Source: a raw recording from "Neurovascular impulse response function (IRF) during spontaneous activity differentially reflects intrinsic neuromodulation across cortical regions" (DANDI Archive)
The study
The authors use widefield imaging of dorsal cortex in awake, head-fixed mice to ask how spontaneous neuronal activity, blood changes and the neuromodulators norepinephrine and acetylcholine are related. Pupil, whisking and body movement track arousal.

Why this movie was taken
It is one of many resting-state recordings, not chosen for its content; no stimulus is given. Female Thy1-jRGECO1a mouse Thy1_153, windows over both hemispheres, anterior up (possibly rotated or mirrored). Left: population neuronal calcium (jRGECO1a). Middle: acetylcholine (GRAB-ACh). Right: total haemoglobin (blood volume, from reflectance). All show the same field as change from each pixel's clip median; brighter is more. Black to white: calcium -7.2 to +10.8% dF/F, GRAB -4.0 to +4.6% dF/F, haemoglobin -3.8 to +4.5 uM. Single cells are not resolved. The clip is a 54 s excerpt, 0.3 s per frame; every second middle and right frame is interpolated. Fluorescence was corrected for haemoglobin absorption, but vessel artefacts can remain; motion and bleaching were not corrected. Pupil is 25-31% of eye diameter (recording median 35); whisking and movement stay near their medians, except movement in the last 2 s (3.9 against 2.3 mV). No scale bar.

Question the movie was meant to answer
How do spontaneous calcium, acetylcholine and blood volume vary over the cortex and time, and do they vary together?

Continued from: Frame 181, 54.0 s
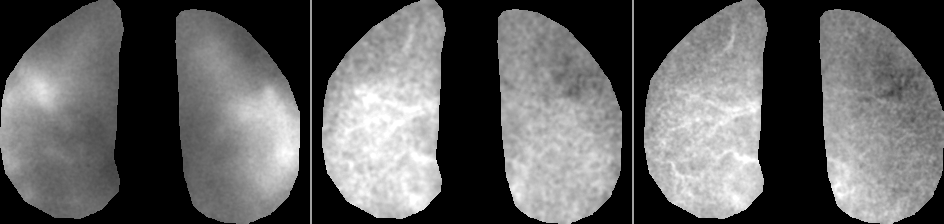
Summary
In this quiet, low-arousal mouse, excitatory populations fire in brief bursts that end in shared silences, usually mirrored across hemispheres (left-right correlation 0.7 to 0.96 by region), suggesting callosal or common thalamic drive. Large bursts recur (8.7, 13.8, 22.5, 25.5, 27.0, 28.2, 43.5, 50.7, 53.4 s). Several recruit lateral and medial frontal cortex while anterolateral cortex stays low; 27.0 s is the anterolateral exception. Between them, activity alternates between anterolateral and middle or posterior territories (18.3-19.5, 31.5-33.9, 36.0-38.7 s).

Vessels smooth these events. Blood often fills the active territory about 1 s later (4.2, 21.0, 28.2-29.4, 37.2, 46.2, 48.0, 54.0 s), fitting arteriolar dilation, but response size varies: the bursts at 13.8 and 22.5 s bring modest filling, those at 8.7, 43.5 and 50.7 s little. The emptying to 17.4 s, the start of its refilling and the emptying after 40.2 s are not fully explained by calcium, so vasomotion or unmeasured norepinephrine may contribute.

Acetylcholine probably surges from 39.0 s, with slight whisking and movement before the pupil's widest point, and at 52.2 s, with increased movement. Most other GRAB-ACh changes follow blood and probably include residual absorption.

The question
The movie answers partly. Calcium varies fastest and most regionally. Blood varies more slowly and correlates best with local calcium 0.9 to 1.2 s earlier (r about 0.5). Anterolateral firing and filling at 36.0-37.2 s, and the bursts at 27.0 and 28.2 s with filling in the same order by 29.4 s, show this best; the 31.5 s frame shows anterolateral firing whose pattern blood carries by 33.9 s. GRAB-ACh follows blood at zero lag (r 0.85, about 1% per uM), which limits comparison, as the vessel-shaped changes at 43.2 and 54.0 s show. What exceeds blood, mainly at 39.0-41.4 s, is broad and not tied to single bursts. In another recording from this mouse, with a wide pupil, calcium changes were less abrupt and did not lead blood positively, so the relation depends on state or varies between recordings. One 54 s excerpt cannot establish cause.

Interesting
1. Bursts and silences recur within about a second under a constricted pupil (43.2-43.5 s). Calcium drops up to 6% in 0.3 s, against about 2.5% or less in three other recordings, including this mouse when aroused. Cortex may be drowsy, with slow active and silent states; head-fixed mice often fall asleep, with more delta activity and tighter coupling between neurons and blood (PMC7758068). The pattern is clear but sampled too slowly to give its true frequency; the state is uncertain. Field potentials and EMG, compared across pupil sizes, would test it.

2. Anterolateral and middle or posterior cortex repeatedly alternate in both hemispheres, and blood can inherit the alternation (31.5-33.9, 46.2-48.0 s). Competing networks or a travelling wave could cause this. I am fairly confident of the alternation, not its mechanism. Lagged correlations across full sessions, then thalamic or callosal silencing, could separate them.

3. The 39 s acetylcholine surge accompanies calcium silence and precedes vessel emptying. Acetylcholine might help suppress firing, or norepinephrine released in the same small arousal might constrict vessels; with one episode, confidence is low. Averaging many surges, a ligand-insensitive GRAB control, simultaneous norepinephrine imaging and selective stimulation of basal forebrain or locus coeruleus would test this.

